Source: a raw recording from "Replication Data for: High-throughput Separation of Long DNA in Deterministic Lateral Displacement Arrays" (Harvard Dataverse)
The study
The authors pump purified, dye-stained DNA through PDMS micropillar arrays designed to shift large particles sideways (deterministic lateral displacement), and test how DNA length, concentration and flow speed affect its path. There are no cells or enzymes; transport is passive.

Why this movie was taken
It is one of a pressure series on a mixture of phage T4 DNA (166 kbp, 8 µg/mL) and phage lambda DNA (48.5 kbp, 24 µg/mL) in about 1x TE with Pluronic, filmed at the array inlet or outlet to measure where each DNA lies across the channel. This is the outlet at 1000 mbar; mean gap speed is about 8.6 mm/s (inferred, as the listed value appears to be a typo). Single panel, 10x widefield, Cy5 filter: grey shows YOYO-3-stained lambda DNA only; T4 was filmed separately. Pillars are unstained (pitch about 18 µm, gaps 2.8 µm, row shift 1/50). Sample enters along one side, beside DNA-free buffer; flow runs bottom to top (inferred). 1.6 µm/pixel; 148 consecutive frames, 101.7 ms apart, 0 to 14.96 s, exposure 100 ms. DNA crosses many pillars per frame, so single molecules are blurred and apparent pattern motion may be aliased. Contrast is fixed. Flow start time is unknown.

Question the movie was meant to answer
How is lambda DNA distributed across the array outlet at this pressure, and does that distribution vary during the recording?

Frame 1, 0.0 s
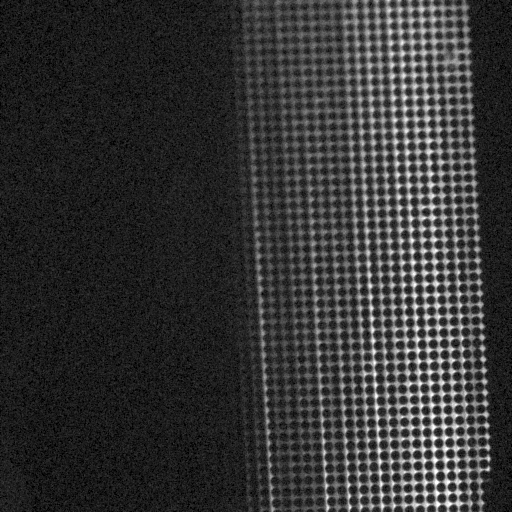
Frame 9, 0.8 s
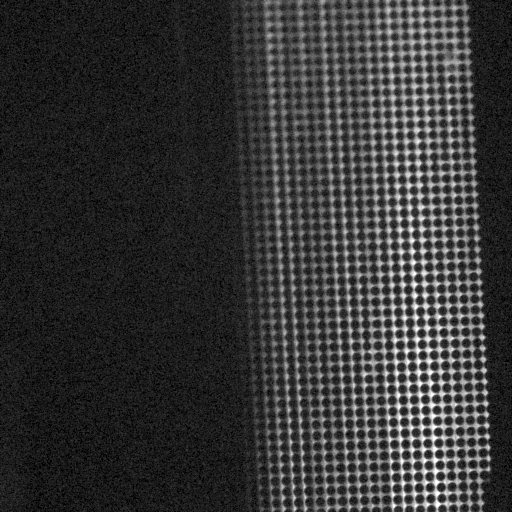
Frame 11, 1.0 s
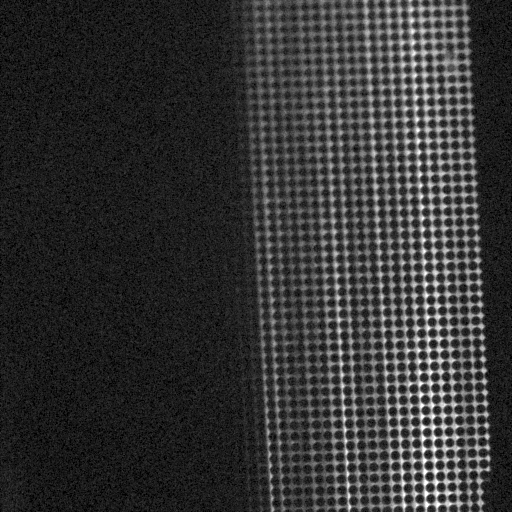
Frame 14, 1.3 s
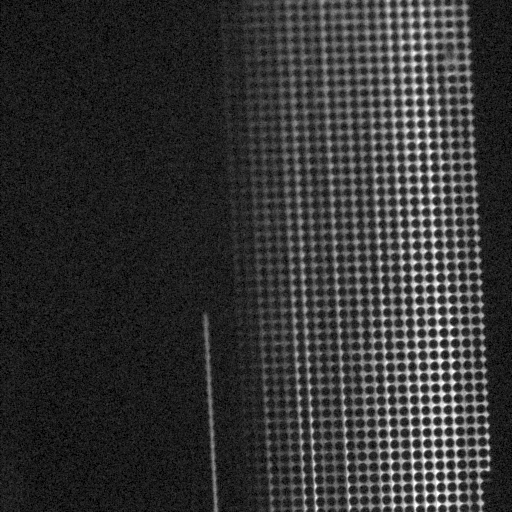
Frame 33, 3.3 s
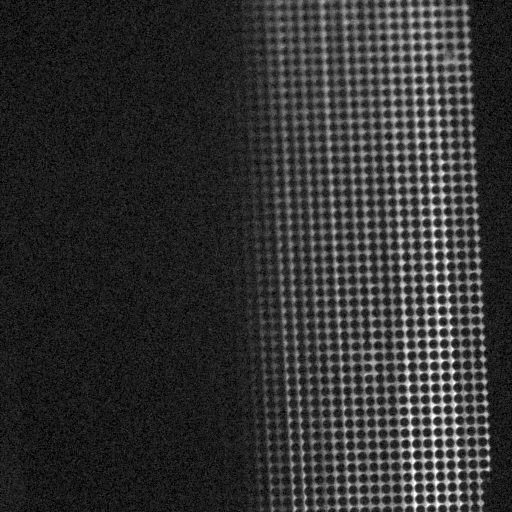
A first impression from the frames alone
Lambda arrives in single-column packets far larger than molecular counting noise. Seen: adjacent columns brighten and fade almost independently within a few exposures. Examples are the twin lanes at 5.5 s, the separated lanes at 9.8 s, the nearly lane-free state at 13.0 s and the strong lanes again at 13.2 s. The notes give about 10% variation per column near the wall and over 40% near the edge. Established: 24 µg/mL of 48.5 kbp DNA is roughly half a molecule per cubic micrometre, so for a channel several micrometres deep (depth is assumed) each pore holds hundreds of molecules and each column thousands per exposure. Independent molecules should then vary by about 1% or a few percent. Inference: thousands of molecules arrive together as filaments or DNA-rich parcels one column wide. Possible origins are incomplete mixing, loose T4-lambda networks, uneven release at the inlet, or elastic focusing upstream. The near-absence of coupling between neighbouring columns is hard to reconcile with a coherent wave.

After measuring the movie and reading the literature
DNA leaves the pillar array in lumpy streams
In one recording of DNA leaving a pillar array, all 23 measured lanes were 3 to 14 times patchier than independent molecules should be, in stretches about half a millimetre long that travel with the flow; where the patches form was not tested.

What could not be tested comes first: no inlet, dilute, lambda-alone or dye recording was available, so neither the origin nor the mechanism of the lumps is shown.

What is seen is solid for this movie. All 23 of 23 columns fluctuate above pixel noise, with CV from 42% at the displaced edge to 5% at the wall. Replacing the reader's assumed depth with the paper's throughput, each column should carry about 320-5,900 lambda molecules per exposure. Every column is 3.2 to 13.9 times more variable than counting allows. As shot noise this is equivalent to 44-574 molecules per packet, not thousands. The 'lane-free' frame 129 is ordinary (rank 34 of 148).

In the other lambda movies, 22 of 22 columns at 3000 mbar but only 18 of 24 at 200 mbar exceed three times counting noise. Near-independence of neighbours (r = 0.10) repeats in none of four other movies (r 0.22-0.52), so it belongs to this recording, not to the system.

The lumps travel. At 200 mbar they drift downstream at about 1.2 mm/s and stay recognisable across 40 rows. A single frozen pattern with stretches of 0.5-0.8 mm, blurred as the camera would blur it, closely predicts persistence at three speeds spanning 24-fold, and the fluctuation size changes no more than blur predicts. An instability that strengthens with flow would not obviously do that, so I lower in-array waves to 15%. Compact particles alone fail: they would leave sharp-ended streaks, as isolated objects in the clear buffer do, and no frame-to-frame persistence. They may still contribute. Against the frozen-pattern reading, neighbour coupling differs between pressures without explanation, and no single length fits all three speeds exactly.

The account I favour, at about 75%, is upstream unevenness carried along and kept in separate columns because DNA diffuses sideways only micrometres in transit (inference). Sample patchiness, inlet focusing and early instability remain undivided.

The source paper reports stream instabilities for this mixture and 0.5 mm concentration variation for concentrated T4. The nearest paper, PMC10893274, already attributes similar stripes to sample fluctuations and inlet focusing. What remains new is measurement: excess over counting noise column by column, and one parcel length across speeds. Larger apparent packets towards the inner half could suggest cluster-assisted displacement, but the sorting of lumps already present explains it equally, and the innermost columns break the trend. Interest is modest.

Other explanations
1. Compact aggregates as main cause, about 10%; contributor likely. For: isolated streaks have time-integrated brightness about 2-37, overlapping inferred packets of 0.7-9.4. Against: simulated compact objects give fixed-point autocorrelation about 0.01, seen 0.53; isolated streaks show sharp ends within 1-2 rows (positive control, 3 of 3 ends examined in frames 14, 15, 85), whereas the band structure-function exponent is about 1.4 rather than 1.0, except 0.69 at the smallest step, where noise or small objects may enter. Dropping the 7 brightest frames lowers CV only from 25.2% to 22.4% in a typical inner column.
2. Viscoelastic waves arising in the array, about 15%. For: paper's instabilities at mm/s; oblique bands at 200 mbar. Against: patchiness does not grow from 1.4 to 34 mm/s; neighbours nearly uncoupled at 1000 mbar; lambda below overlap, C/C* about 0.62.
3. Whole-stream side-to-side wobble, about 5%: expects conserved total and coupled neighbours, not seen at 1000 mbar; total CV exceeds independence in all 5 movies.
4. Pump or lamp, about 2%: would be common to all columns.
5. Counting or camera noise, below 1% in the main movie (23 of 23 columns); some 200 mbar columns are not above the counting limit.
6. T4-lambda networks: not testable here.

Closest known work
Nearest: PMC10893274 (opened by passages), same group, 400 ug/mL lambda in pillar arrays. Its Fig. 1 caption says vertical stripes are 'most likely a combination of sample concentration fluctuations together with viscoelastic focusing occurring in the inlet channels'. Same: flow-aligned stripes and essentially this explanation. Differs: much higher concentration, other arrays, caption remark only. Left as new: column-by-column size relative to counting noise, and one parcel length fitting three speeds.
PMC9611613 (source, opened): 0.5 mm concentration variation along a concentrated T4 stream and 'instabilities' in this mixture; no single-column analysis found.
PMC10603618 (opened by passages): coherent waves in concentrated lambda; here neighbours are nearly uncoupled and lambda is below overlap.
PMC5430809 and PMC6412290: search openings only; more distant.

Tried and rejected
Camera noise, clipping (about 0.05% of pixels) and lamp flicker rejected. Whole-stream wobble rejected at 1000 mbar. Compact objects as sole cause rejected by simulation, with isolated streaks as sharp-edge control. Frame 129 as a special state rejected. An oblique wave was not detected at 1000 mbar though the same map finds one at 200 mbar. Structure function uninformative at 3000 mbar, where blur exceeds the field. Inlet movie not available.
Could imaging or processing make it? Excerpting no: 148 consecutive frames. The 100 ms exposure does lengthen lanes and lowers variance, and averaging over 390 rows adds persistence; both were put in the simulations and compact objects still fail. Widefield projection through depth hides structure within a lane and cannot create independent lanes. Single fixed contrast and the assumed gamma affect absolute CV modestly; Poisson ratios depend on the inferred speed.

